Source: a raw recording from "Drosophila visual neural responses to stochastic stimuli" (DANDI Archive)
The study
The authors alter ion channel expression in single cell types of the fly's motion-detection circuit and image neurons while flies view visual stimuli. T4 (light edges) and T5 (dark edges) are direction-selective cells; T4 receives excitation from Mi1 and Tm3 and inhibition from Mi4 and CT1. The collection was made to ask how input timing sets the speed tuning of motion detection.

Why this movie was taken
Going by its label (T4T5_GC6f_Mi1), it is a genetic control, with the Mi1 driver and no manipulation. A living female Drosophila's optic lobe is imaged; T4 and T5 carry GCaMP6f, brighter when calcium rises (930 nm excitation). Left: fluorescence, fixed contrast. Right: dF/F against each pixel's 25th percentile in the clip, -60.6% (black) to +330.1% (white). Clip 0-59.69 s, 195 frames, each averaging 4 raw frames (780 of 11199) at a stated 13 Hz (a series header says 3 Hz, taken as an error); 1 px smoothing. Frames appear already motion-corrected, so black margins and jumps can occur; 17 strongly shifted raw frames were moved back. Stripes or uniform flicker are probably stray stimulus light. Stimulus content and times are not stored; scale and orientation are unknown.

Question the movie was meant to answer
Does calcium in T4 and T5 neurons change during the clip in this control fly, and if so where and when?

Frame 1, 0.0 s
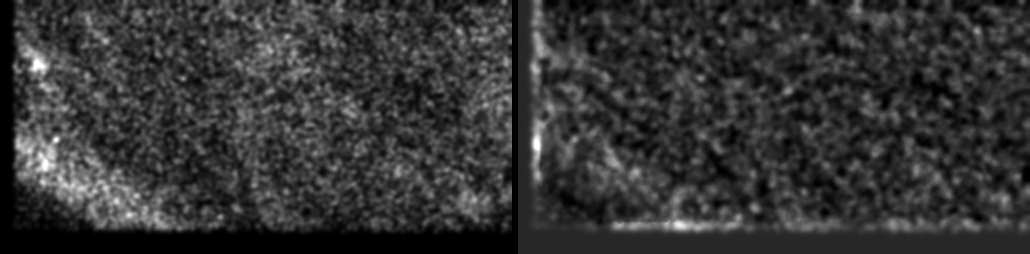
T4 and T5 neurons are the first direction-selective cells of the fly's ON and OFF motion pathways. From other work, T4 dendrites in the medulla compare excitation from Mi1 and Tm3 with differently timed inhibition from Mi4 and CT1, while T5 does an equivalent job for dark edges in the lobula. Both send axons to the lobula plate, where four layers each carry one preferred direction. When a preferred edge passes, depolarization opens voltage-gated calcium channels, and GCaMP6f brightens within fractions of a second and fades over roughly a second or less. This fly carries the Mi1 driver without a channel manipulation, so its responses are the reference for asking how Mi1 timing sets speed tuning.

At the start, T4/T5 processes appear to be near rest. GCaMP6f is strongest in a curved band of neuropil at one edge of the tissue, with a few brighter spots, and much weaker elsewhere; this probably reflects denser labelled arbors as much as calcium, and I cannot assign the band to a particular neuropil or layer. The dF/F is mostly fine photon noise, with at most a faint rise along the band. The bright lines along the tissue margins follow the image-shift border, so they are not evidence of calcium entry.

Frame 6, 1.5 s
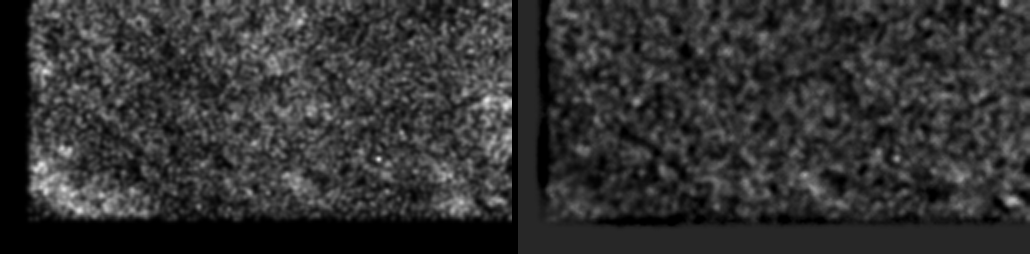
T4 and T5 show no clear calcium response over this interval; the main change is probably movement of the living brain. The faint dF/F rise along the curved neuropil band has sunk into photon noise within about half a second, so it gives little support for a real transient.

From about 1.2 s the tissue border shifts, the compact bright spot beside the band drops out, and the band looks shorter. At the same time a few arbor patches on the far side of the field become more distinct, with weak dF/F increases by 1.5 s. A local calcium rise in those arbors is possible, since GCaMP6f could brighten this quickly. But gains and losses arriving together with the shift fit better with muscle or breathing-like motion carrying different T4/T5 processes into the optical section. If the patches keep brightening once the tissue settles, a calcium response becomes more likely.

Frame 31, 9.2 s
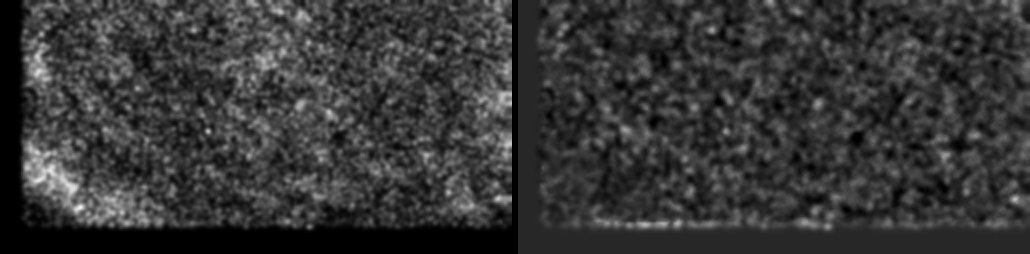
T4 and T5 stay close to resting calcium through this interval, with no response that is both strong and sustained. The curved band remains the brightest neuropil and regains its fuller shape from about 4 s, yet its dF/F stays flat or slightly low. Its brightness therefore reflects steady GCaMP6f signal from dense arbors, not a new calcium rise.

The arbor patches from the last note did not keep brightening. One, away from the band, is still weakly raised at 2.8 s and faintly at 4.0 s, then is lost in noise. Another, near the far tissue corner, looks brighter at 5.5 s but has faded by 6.8 s. Brief local calcium entry into a few T4/T5 processes is possible, but the tissue border is still drifting over these seconds, so arbors slipping through the optical section explain the patches at least as well. By 9.2 s only the image-shift margin stands out in dF/F. Whether a stimulus was showing is unknown, so this quiet does not mean the cells failed to respond.

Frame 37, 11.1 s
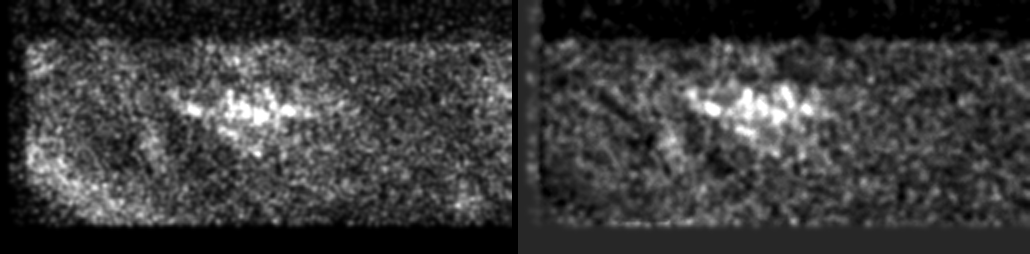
T4 and T5 processes now show the strongest candidate calcium response so far, after staying near rest until about 10.2 s. A small cluster brightens at 10.5 s near the margin that cuts the end of the curved band, the signal extends obliquely inward by 10.8 s, and by 11.1 s a row of distinct puncta deeper in the field is intensely bright, with dF/F near the top of its range. A weaker patch rises between this row and the curved band.

Because T4/T5 arbors are retinotopic, an edge crossing the visual field would activate neighbouring columns in turn, and this steady advance fits such a wave. The puncta are probably individual arbors or small groups of them. The whole field has also lifted slightly since about 9 s, probably stray light from a brightening display, and another control fly of this genotype starts to respond about 11 s into its own recording. Both favour a visual response, perhaps T4 answering a light edge. The large shift at 11.1 s is probably a registration jump, because the border at the band's end moves little. Movement in depth is not excluded.

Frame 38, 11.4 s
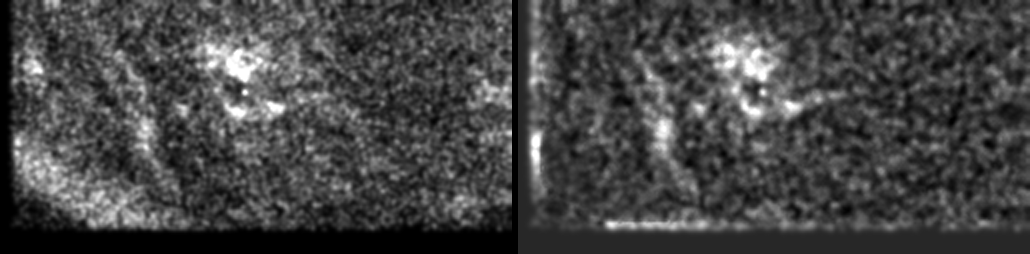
T4 and T5 activity has moved on across the field within about 0.3 s. The row of puncta has broken up, with only a few spots still bright, while a compact cluster now peaks nearer the margin opposite the one where the activity entered at 10.5 s. The weaker patch between the row and the curved band has extended into a thin oblique strand.

The active sites have therefore advanced in one direction for about a second, while the curved band and the strand's brightest point stay in nearly the same place, so one rigid image shift cannot explain it. A calcium wave passing to neighbouring columns could, with GCaMP6f fading where the edge has passed. The strand might be another arbor layer of the same columns, though I cannot identify it. Losing most of the row this quickly is fast for GCaMP6f but within reach: half-decay times of a few tenths of a second are reported in other neurons (PMC5138832). The disappearance of the black strip is a registration step, so it does not show that the brain moved. Some movement in depth could still contribute.

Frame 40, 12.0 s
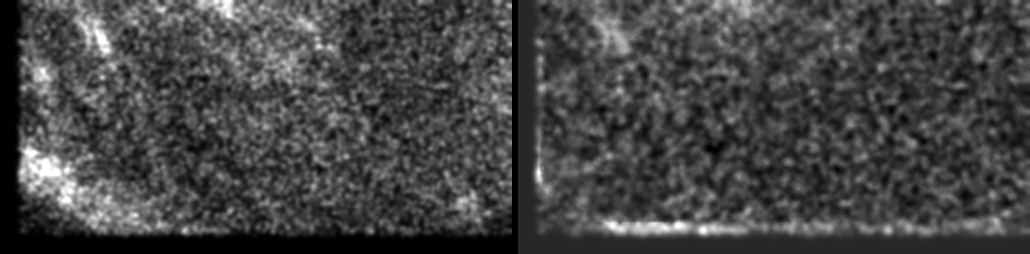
T4 and T5 processes finish a sweep across the field: the active sites entered at one margin at 10.5 s and leave at the opposite one by 12.0 s. The remaining puncta give way to a softer patch nearer that far margin at 11.7 s, and by 12.0 s only a trace is left there. The oblique strand travels the same way, ending as a short segment close to the same margin.

A retinotopic wave explains this well, because parallel layers of the same map should be crossed in the same direction by one edge. Movement in depth could shift the section through tilted layers too, but a single steady passage from one margin to the other is less natural for it. The curved band, until now steady, brightens as the wave ends: its dF/F rises from about 10–17% before 10.8 s to nearly 50% at 12.0 s. This is more than the slow lift of the background can give, so the band's cells probably respond too, about a second after the first puncta.

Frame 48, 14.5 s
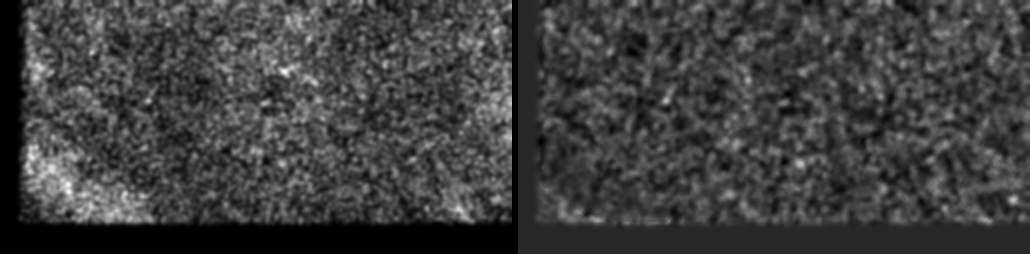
T4 and T5 return toward resting calcium, with no new response through 14.5 s. The last active piece, the short strand near the far margin, is still visible at 12.3 s, though weaker in dF/F, and has sunk into noise by 12.9 s. It dims roughly in place while the image-shift border is nearly steady, as expected if calcium is being cleared and GCaMP6f is releasing it. The curved band fades more slowly, from nearly 50% dF/F at 12.0 s to about 25% by 14.5 s, which also suits clearance after a real response.

The field does not go back to its starting brightness. Tissue between the labelled layers stays lighter than before 9 s, with no sharp structure in the increase. This is best read as stray light from a display that has become brighter, not as calcium held high in every arbor. It supports a light edge having crossed the screen.

A small spot on the margin side, above the curved band, brightens at 14.2 s and is mostly lost by 14.5 s. It appears just as the tissue border shifts again, so an arbor briefly entering the section explains it better than activity.

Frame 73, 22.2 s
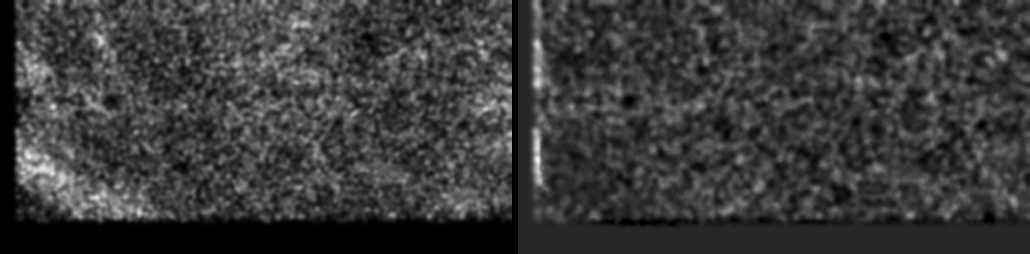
T4 and T5 stay near resting calcium from 14.5 to 22.2 s, with no local response that stands out from photon noise in the interior of the tissue. The whole field nevertheless remains lighter than in the first 8 s, by nearly the same absolute amount in dim and densely labelled tissue. A calcium rise would scale with labelled arbors, so this plateau is probably stray light from a bright, steady display. T4 and T5 respond mainly to moving contrast, and their quiet under steady light fits that. The curved band is lifted only by the same amount, so its brightness still reflects dense labelled arbors.

On the side away from the band, arbor patches are more distinct at 15.7 s and again around 19.7 s, and a small spot near the far corner is raised in dF/F at 15.7 s and faintly at 18.5 s. Each is weak and none persists to 22.2 s, so small local calcium rises are possible, but arbors slipping through the optical section fit equally well because the tissue is still drifting. The line strengthening beside the band follows that drift and is an image-shift edge, not activity.

The bright structures of 10.5 to 12 s do not return in this interval. By 22.2 s the background has begun to dip slightly.

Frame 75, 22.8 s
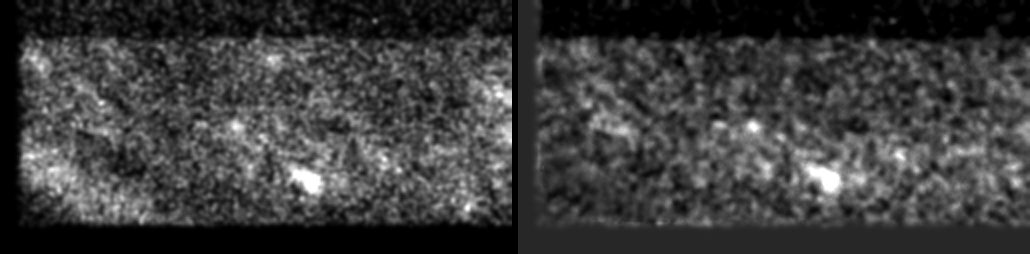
T4 and T5 processes brighten strongly again, giving a second candidate calcium response about 12 s after the first. The interior is at noise level at 22.2 s. Two adjacent puncta appear near the margin at the band's end at 22.5 s, and by 22.8 s a larger, more intense cluster occupies nearly the same place, joined by smaller puncta deeper in the field and a diffuse rise around them. A weak oblique patch also rises between these arbors and the curved band. The response enters from the same side as the first, but most of the bright sites differ, so partly different arbors are involved.

Rapid calcium entry into a few arbors, then neighbouring ones, would fit GCaMP6f's rise. The puncta appear before the large correction shift at 22.8 s, which again leaves the border at the band's end in place and is probably a registration jump. The curved band shows no matching dF/F rise this time. The background had just dipped, and another control fly also begins a second response about 23 s into its recording. Shared timing in separate animals makes a repeated stimulus much more likely than a body movement.

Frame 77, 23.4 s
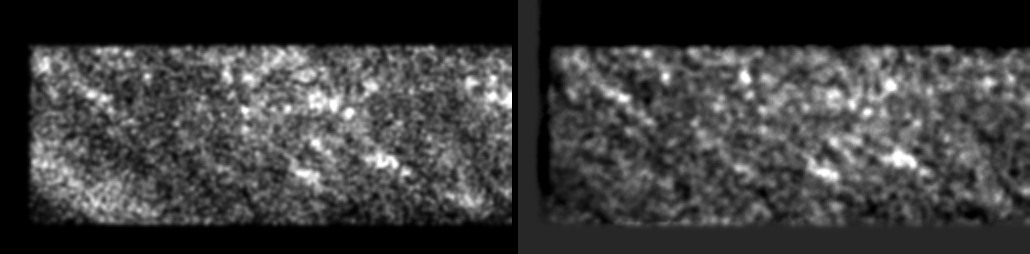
T4 and T5 processes stay active, and the active set spreads from one cluster to many arbors within about 0.6 s. The first cluster is smaller at 23.1 s but stays strongly raised in nearly the same place through 23.4 s. A neighbouring cluster farther from the curved band strengthens over the same frames, and by 23.4 s many puncta have appeared toward the opposite tissue margin. The oblique patch nearer the band sharpens into a thin strand.

Calcium entering successive retinotopic arbors would produce this recruitment, which spreads toward the same side as the first sweep did. The first cluster's persistence suits GCaMP6f better than one structure sliding past. The black strip along the far margin hides any activity there; it comes from registration and is not by itself evidence of brain movement. The curved band looks thinner at 23.4 s because its edge is partly cut off, while its dF/F stays level. Some movement in depth may sharpen a few arbors, but it is not needed for the spread as a whole.

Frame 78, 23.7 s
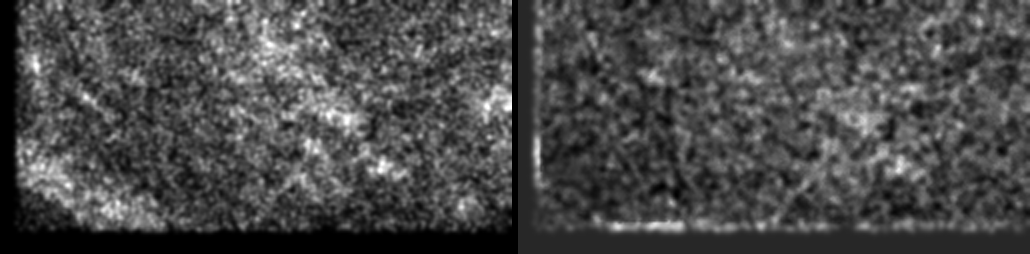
T4 and T5 calcium has passed its peak, but the signal softens and does not collapse. Averaged over the tissue visible in both views, the extra dF/F falls by about 40% between 23.4 and 23.7 s, and the area of strongly raised arbors by about half. The sharp puncta of 23.4 s blur together, and the first cluster falls to about a third of its extra signal. Much of the interior remains diffusely raised, which is brighter than before the event.

A fall of this size within one interval is compatible with GCaMP6f decay, since half-decay times of a few tenths of a second are reported in other neurons (PMC5138832). In the same step the large registration strip disappears and the tissue is drifting, so some of the lost sharpness may be defocus.

Two patches away from the band, including the neighbouring cluster, stay near their earlier places, softer and still raised in dF/F. The oblique strand survives as a faint segment in fluorescence but barely in dF/F. The curved band shows its full thickness again without a dF/F rise.

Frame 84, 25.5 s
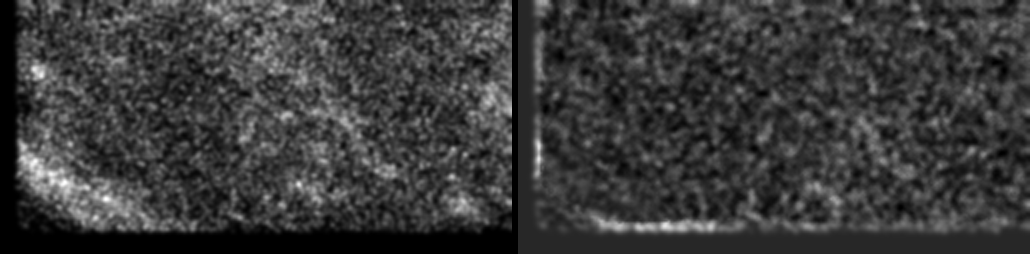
T4 and T5 arbors on the side away from the curved band stay bright for about another second, then return to rest by 25.5 s. The two soft patches left at 23.7 s sharpen at 24.0 s into puncta along an oblique row, which stays clearly raised in dF/F until about 24.9 s. It breaks into isolated spots at 25.2 s and is almost gone from dF/F at 25.5 s, though its thin track remains in fluorescence, probably as resting signal from labelled processes.

This fading, mostly in place, suits calcium clearance and GCaMP6f decay. The sharpening after 23.7 s is not simple decay: either calcium entered again or the arbors came into better focus. The curved band stays level in dF/F, so no recovery in depth is evident there.

From about 24 s the whole field also begins to dim, including tissue without bright arbors. That is probably the display darkening, and part of the diffuse loss is therefore not calcium. A dark edge crossing the screen would explain both the dimming and the response, which would make T5 the likelier source.

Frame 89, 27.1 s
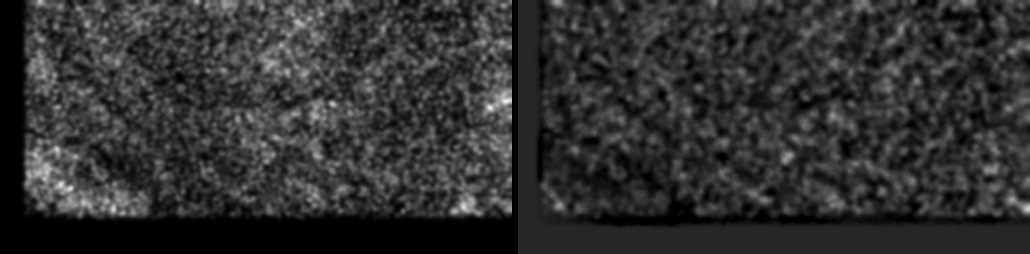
T4 and T5 arbors complete their return to resting calcium and show no new response through 27.1 s. A single weak punctum from the oblique row is still slightly raised in dF/F at 25.8 s and is lost in noise by 26.2 s. The row's thin fluorescent track fades too, which weakens my suggestion that it was purely resting signal; it was probably a last trace of calcium, though an arbor leaving focus is possible. The background has now fallen close to its level in the first 8 s, as expected if the display is dark again.

From 26.8 s the brain shifts again, and by 27.1 s the curved band is cut short while dF/F turns dark along the adjoining margin. That loss comes from the correction border moving over labelled neuropil and does not mean calcium fell in those cells. A small spot near the far tissue edge brightens at 27.1 s, but its dF/F rise is hardly above noise. This shift brings none of the strong puncta of the earlier events, so sideways movement of this size does not produce them.

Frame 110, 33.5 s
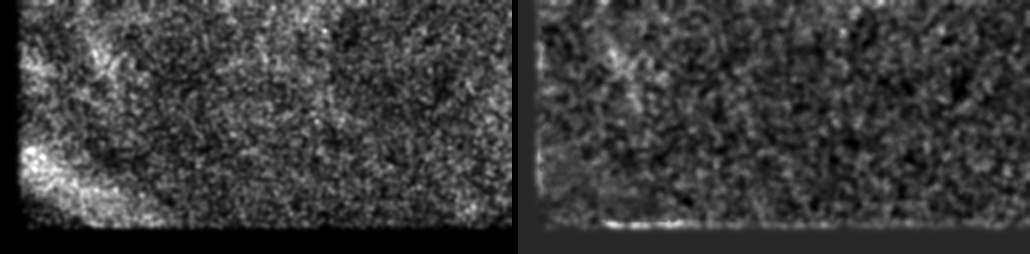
T4 and T5 arbors stay near resting calcium until about 32.9 s, then a patch between the curved band and the tissue interior brightens at 33.2 s and is still raised at 33.5 s, in fluorescence and dF/F. It is oblique and lies near where a strand formed in the earlier events. It begins about 11 s after the second event, close to the 12 s before that, which suits a repeated stimulus. The background, low since about 26 s, is rising again, so a light edge may be entering the screen. The deeper puncta have not joined the patch.

The curved band brightens with it. Its dF/F goes from at most about 16% to more than 30% within one view at 33.2 s, although the border then hides slightly more of it, and stays there at 33.5 s. As in the first event, this is more than the background change can give, so a calcium rise in the band is likely; a change in depth could add to it. An isolated spot at 31.4 s is absent from the neighbouring views and is not evidence of a sustained response.

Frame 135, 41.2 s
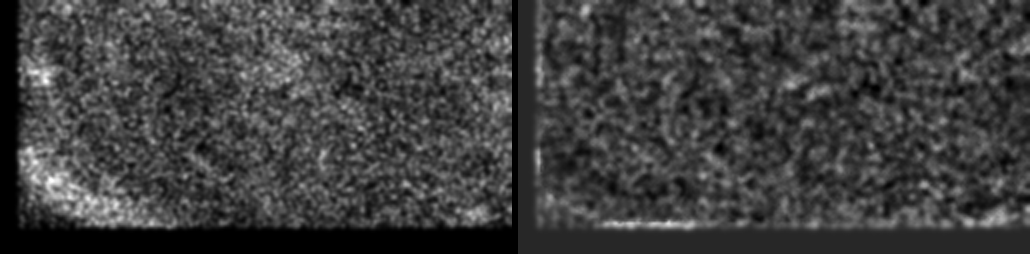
T4 and T5 arbors give a third strong candidate calcium response just after 33.5 s. By 33.8 s a bright cluster stands at the margin far from the band's end, with dF/F near 300%. It is still strong at 34.2 s, spreads inward as weaker puncta at 34.5 s, and is close to noise by 34.8 to 35.1 s. The strand nearer the curved band shifts the same way and ends as a short bright tip at 34.5 s.

This sweep runs opposite to the first two, starting where the first one ended, and most of its sites differ. A light edge moving the other way across the retinotopic map, driving arbors with another preferred direction, would explain both. The same control fly that shared the earlier times responds again from about 33 s, and its active sites also reverse direction. Brain movement would hardly coincide across two animals.

By 37 s the background has climbed back to its bright plateau, and the arbors then stay at rest through 41.2 s. The curved band settles to the level expected from that added light. A small spot beside the margin is distinct at 36.0 s and again at 41.2 s with little dF/F gain, as expected for a resting labelled process moving in and out of the section.

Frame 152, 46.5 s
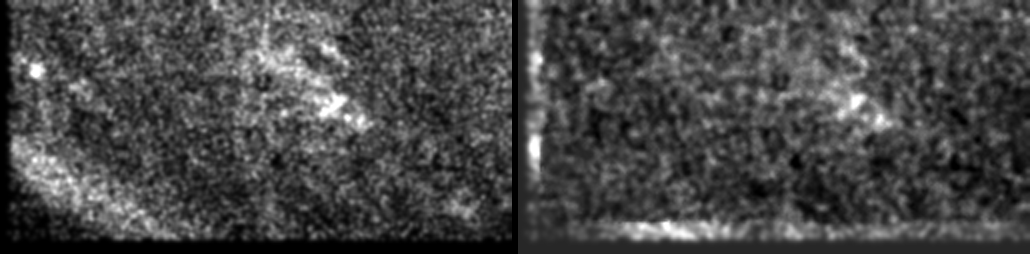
T4 and T5 arbors brighten again in a fourth candidate calcium response, after staying near noise level in the interior until about 45.8 s. At 46.2 s an oblique row appears near the margin far from the band's end, with a separate patch nearer the band. By 46.5 s the row has advanced deeper into the tissue and is moderately to strongly raised in dF/F, with a short separate strand beside it and a diffuse rise around it. Calcium entering successive retinotopic arbors would produce this.

The onset comes about 13 s after the third event began, so the 11 to 13 s spacing holds. The other control fly of this genotype also responds from about 46 s. The background was at its bright plateau and has just dipped, as it did before the second event, so a dark edge is a reasonable guess, with T5 the likelier source. The sweep enters from the same side as the third event.

The tissue border shifts only slightly across the onset. The band lengthens with that shift without a clear dF/F rise inside it, and the bright margins are correction edges.

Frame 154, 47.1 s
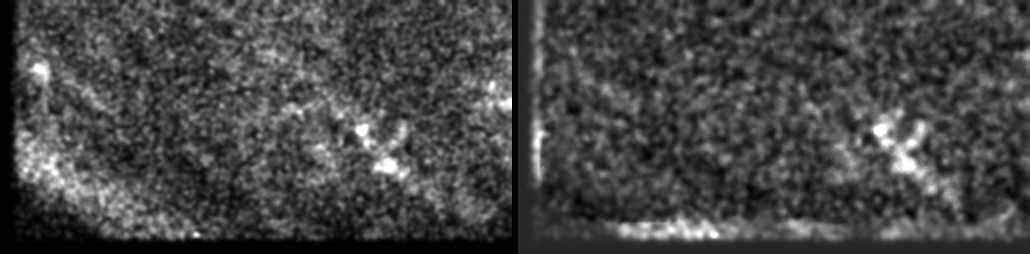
T4 and T5 arbors intensify and then hold most of their signal, so the fourth candidate response is strongest around 46.8 s. The row of 46.5 s gives way to brighter clusters farther from the margin where it entered, with a new branch beside them. By 47.1 s these clusters are smaller or reshaped but still strongly raised in dF/F near the same sites, as expected if calcium had entered and GCaMP6f had begun only a slow decay.

The main advance, between 46.2 and 46.8 s, far exceeds the shift of the curved band and margin spot, so rigid sideways motion cannot produce it. Recruitment of neighbouring retinotopic arbors fits well. The sites overlap those of the second event, but the sweep runs the other way, as if an edge of the same polarity were moving in the opposite direction. The margin spot stays equally sharp from 46.2 to 47.1 s, so no general change of focus accompanies the advance.

A thin strand nearer the band peaks at 46.8 s and has lost about two thirds of its rise by 47.1 s. That is fast for GCaMP6f, so slight movement of this layer may add to decay. The band shows no matching rise.

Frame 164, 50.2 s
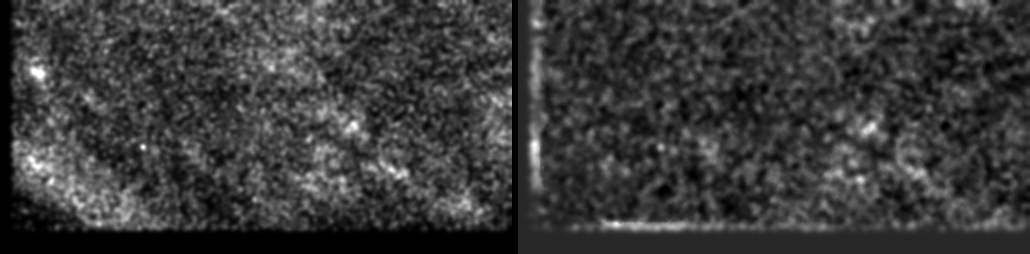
T4 and T5 arbors lose part of the fourth event's signal within about 0.6 s and then keep a weaker rise for several seconds. By 47.7 s the intense clusters are a soft, weakly raised patch near the first site, with a faint track at 48.0 s. The resting spot beside the curved band stays sharp to that point, so calcium clearance with GCaMP6f decay explains this fall better than defocus.

The near disappearance at 48.6 s is different: the resting spot dims at 48.3 and 48.6 s, so the arbors were probably also out of focus. Weak puncta are back near the original sites at 49.2 s, soften with the spot at 49.5 s and return with it at 49.8 and 50.2 s. Compared only when the spot is sharp, the arbors keep about half of their peak rise at 49.2 s and 50.2 s. That outlasts a single GCaMP6f decay, so calcium probably stayed raised or entered again in a few arbors. Over the same seconds the whole field slowly dims, probably because the display is darkening, and these arbors may be responding to that.

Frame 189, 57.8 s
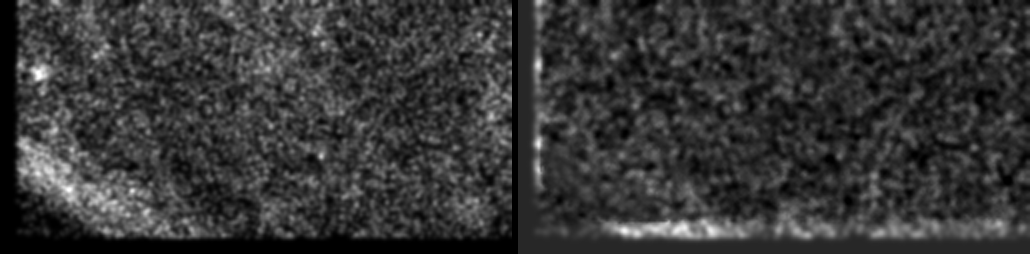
T4 and T5 arbors finish returning to resting calcium and stay there through 57.8 s. The weak puncta left deep in the tissue at 50.2 s are only faint, diffuse traces by 51.4 s and are at noise level by 52.6 s. The resting spot beside the curved band stays sharp across these same moments, so loss of focus at that spot's depth does not explain the fading. Calcium clearance with GCaMP6f decay therefore gains support. Arbors at another depth could still have left the section.

The spot dims at 54.2 and 55.4 s and partly recovers later without the puncta returning, so modest focus drift alone does not recreate the events. The curved band shows no clear internal dF/F rise. The background has fallen back to its low level by about 52 s, as after the second event, and the arbors are quiet under this steady dim light just as they were under steady bright light. Toward 57 s it begins to lift slightly. A 12 s rhythm would bring the next response at about 58 to 59 s.

